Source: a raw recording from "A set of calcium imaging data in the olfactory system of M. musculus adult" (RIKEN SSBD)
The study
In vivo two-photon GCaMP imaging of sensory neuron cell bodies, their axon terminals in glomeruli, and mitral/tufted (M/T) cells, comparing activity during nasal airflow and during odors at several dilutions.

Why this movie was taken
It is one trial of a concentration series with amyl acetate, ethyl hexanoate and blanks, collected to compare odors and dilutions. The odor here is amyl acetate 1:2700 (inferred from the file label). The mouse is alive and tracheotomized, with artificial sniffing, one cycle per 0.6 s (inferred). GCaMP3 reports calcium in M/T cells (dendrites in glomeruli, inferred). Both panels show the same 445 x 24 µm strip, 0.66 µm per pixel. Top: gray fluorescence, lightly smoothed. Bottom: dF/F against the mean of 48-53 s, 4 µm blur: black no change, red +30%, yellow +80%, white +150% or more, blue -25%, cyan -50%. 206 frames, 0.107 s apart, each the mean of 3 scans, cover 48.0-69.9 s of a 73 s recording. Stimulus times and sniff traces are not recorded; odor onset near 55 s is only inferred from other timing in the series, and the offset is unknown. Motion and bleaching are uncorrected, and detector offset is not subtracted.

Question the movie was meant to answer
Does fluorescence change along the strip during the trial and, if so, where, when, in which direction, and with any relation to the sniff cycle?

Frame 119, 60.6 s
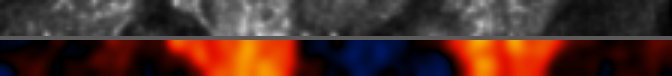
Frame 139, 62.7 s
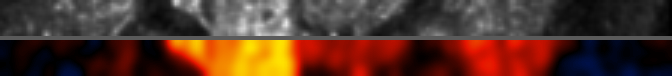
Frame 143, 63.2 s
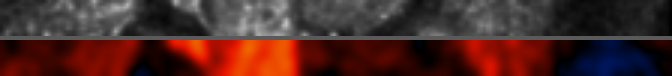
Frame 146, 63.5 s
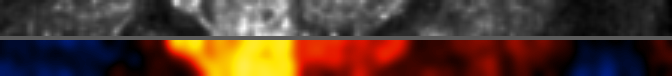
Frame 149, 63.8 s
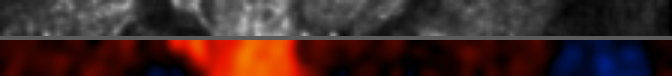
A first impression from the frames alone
Middle glomerulus goes from quiet and low during odor to strong sniff-locked overshoot within one cycle of the presumed offset. Seen: this territory is 1-9% low and nearly rhythmless while both neighbours are excited. It rises from about 8% low at 61.4 s to about 20% up at 61.7 s, then peaks at 20-35% on later sniffs, against about 6% before odor. Spillover of neighbour light cannot explain it: when the first glomerulus was brightest, near 140%, the middle did not brighten as a whole. Inference: release from inhibition by the second glomerulus or by short-axon and periglomerular cells, post-inhibitory excitability, or a true odor-off input. My notes say it recurs in all four odor trials and not in the blank.

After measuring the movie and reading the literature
Quiet glomerulus rebounds when odor apparently ends
In one mouse, a smell-processing unit that pulses with each puff of nasal air was damped during odor in all four odor trials, then jumped above its starting level within about one puff of the presumed odor end and pulsed about 1.4 to 1.8 times more strongly, relative to that trial's own start, for about three seconds.

The decisive tests cannot be run here: there is no imaging of sensory terminals, no drug, no varied odor duration and only one blank. What follows is a well-repeated observation with an open cause, in one mouse and one field.

The strip crosses several glomeruli whose output dendrites carry a calcium indicator. The middle one pulses with each artificial sniff even without odor, so nasal airflow probably drives it (inferred). In all four odor trials, amyl acetate and ethyl hexanoate at two dilutions each, the pulse shrinks and mean signal falls slightly while other glomeruli brighten. At 61.6-61.8 s it jumps above every pre-odor value. In the main movie it goes from 10% low to 30% high in three frames. For about three seconds the mean is 19-25% up and the pulse is 1.4-1.8 times that trial's baseline, at its old phase. The blank has no dip and no change of rhythm; its mean steps up 5%.

Several results narrow this. The blank's ordinary pulse is larger than the odor trials' starting pulse, and only the two amyl acetate rebounds clearly exceed it; a lowered starting level may contribute. The enlargement fades, and in the last 2.4 s it is resolved in three of four trials. Dividing by the raised mean leaves 1.19-1.50 early and 1.02-1.31 late, so indicator nonlinearity could supply some of it. The dip is patchy. The blank is not inert: its right region rises 49% and its left falls 15% in the same window, which supports the offset time but shows that the air stream changes something.

Processing is unlikely to have made it. Averaging three scans still leaves over five frames per sniff and is constant through the movie; the baseline window ends before odor; stray light is at most about 5%; nothing in the territory clips in the main movie; drift is negligible. The excerpt hides earlier carry-over and the final 3 s.

The proposed mechanism is partly supported. The second glomerulus cannot be the specific inhibitor, because it barely responds to ethyl hexanoate 1:2700. The aftereffect is also wider than the middle: the first glomerulus's pulse grows 1.9-3.2 times in four of four trials, and the left rebounds in two of two amyl acetate trials (8% and 22%) though not in ethyl hexanoate, where it was excited and undershoots. Bulb-circuit release and sensory-neuron origin both remain.

The nearest paper opened, PMC3578271, already reports rebound after odor inhibition and glomerular off-signals. What is left as new is the form: the baseline sniff rhythm returning, transiently enlarged, at unchanged phase. The probable source paper could not be read and may plot it.

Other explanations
1. Inhibition from the second glomerulus specifically, about 7%. Against: it is only +17 to +21% in Ehx2700, and climbs 17 to 81% in Ehx900, yet M's dip and rebound are alike. The first glomerulus as sole source is unlikely: still +93% after offset in Aa2700 while M overshoots.

2. Sensory-neuron origin, about 35%. For: M/T suppression is nearly always mirrored in glutamate input (PMC8059884). Untested here.

3. Residual low odor exciting M, about 12%. For: the first glomerulus stays high. Against: in Aa2700 the second glomerulus's rhythm falls 31.6 to 2.5% at offset while its mean is +34% (30.8 to 3.2% in Aa900); M keeps its baseline phase; both dilutions look alike.

4. Air or valve step at offset, about 6% as main cause. For: the blank is not inert (right region +49%, left -15%, M +5% at the same moment). Against: blank M amplitude unchanged, gain 1.03. Only one blank.

5. Lowered pre-odor baseline in odor trials, for example carry-over from earlier trials. For: blank baseline amplitude is higher. Could explain part of the relative gain; cannot explain the within-trial step. Not testable with these excerpts.

6. Spillover. First glomerulus +200% gave at most +10% in the adjacent part of M, so ≤5% coupling and ≤5% of the +25%. Excluded as main cause.

7. Motion or focus, under 3%. Mean shift after offset ≤0.1 px, pattern correlation 0.979-0.988 in odor trials; no z-stack.

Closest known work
Nearest: PMC3578271 (opened). In mouse juxtaglomerular neurons in vivo, inhibited cells resume firing quickly after odor, 4 of 7 with rebound above baseline; of 91 glomerular regions 11% INHIBITED, 2% OFF. Same: suppression then rebound, glomerular OFF signals, an amyl acetate odor (isoamyl). Differs: mainly juxtaglomerular cell bodies; passages read do not mention a phase-preserved sniff rhythm. Left as new: only that the rebound in an M/T glomerulus takes the form of the baseline sniff rhythm at unchanged phase, in one field.

PMC4219419 (opened): occasional mitral off-responses, none in almost 1000 external tufted cell-odor pairs. Differs: single cells.

PMC8127944 (opened): extends its response window 1 s because inhibition induces tufted rebound (cites Cavarretta 2018). Differs: not measured in the passages read.

PMC8059884 (opened): suppression mirrored in glutamate input; cites mitral rebound discharge. Differs: no rebound result in the passages read.

PMC11908152 (opened): suppressed M/T glomeruli; no offset passage returned.

PMC7335155 (opened): odor antagonism in sensory neurons; no rebound passage returned.

PMC13116878 (opened): airflow contributes to basal glomerular activity.

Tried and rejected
- My first wording, 'enlarged for at least 8 s': withdrawn. Late gain holds in 3 of 4 trials and shrinks to 1.02-1.31 after dividing by the mean. Only the raised mean lasts to the end, in 4 of 4 (+8 to +16%).
- Second glomerulus as sole inhibitor: rejected.
- Rebound scaling with local dip depth: r = -0.61, -0.24, 0.84, 0.68 for Aa2700, Aa900, Ehx900, Ehx2700. Inconsistent, no claim.
- Absolute brightness across movies: M baseline is 0.41 in the blank and 0.17-0.20 in odor trials, so display scaling or brightness differs and absolute units were not compared.
- Spillover, clipping, in-plane drift: rejected as main cause.
- Another dilution (file 16): not available.

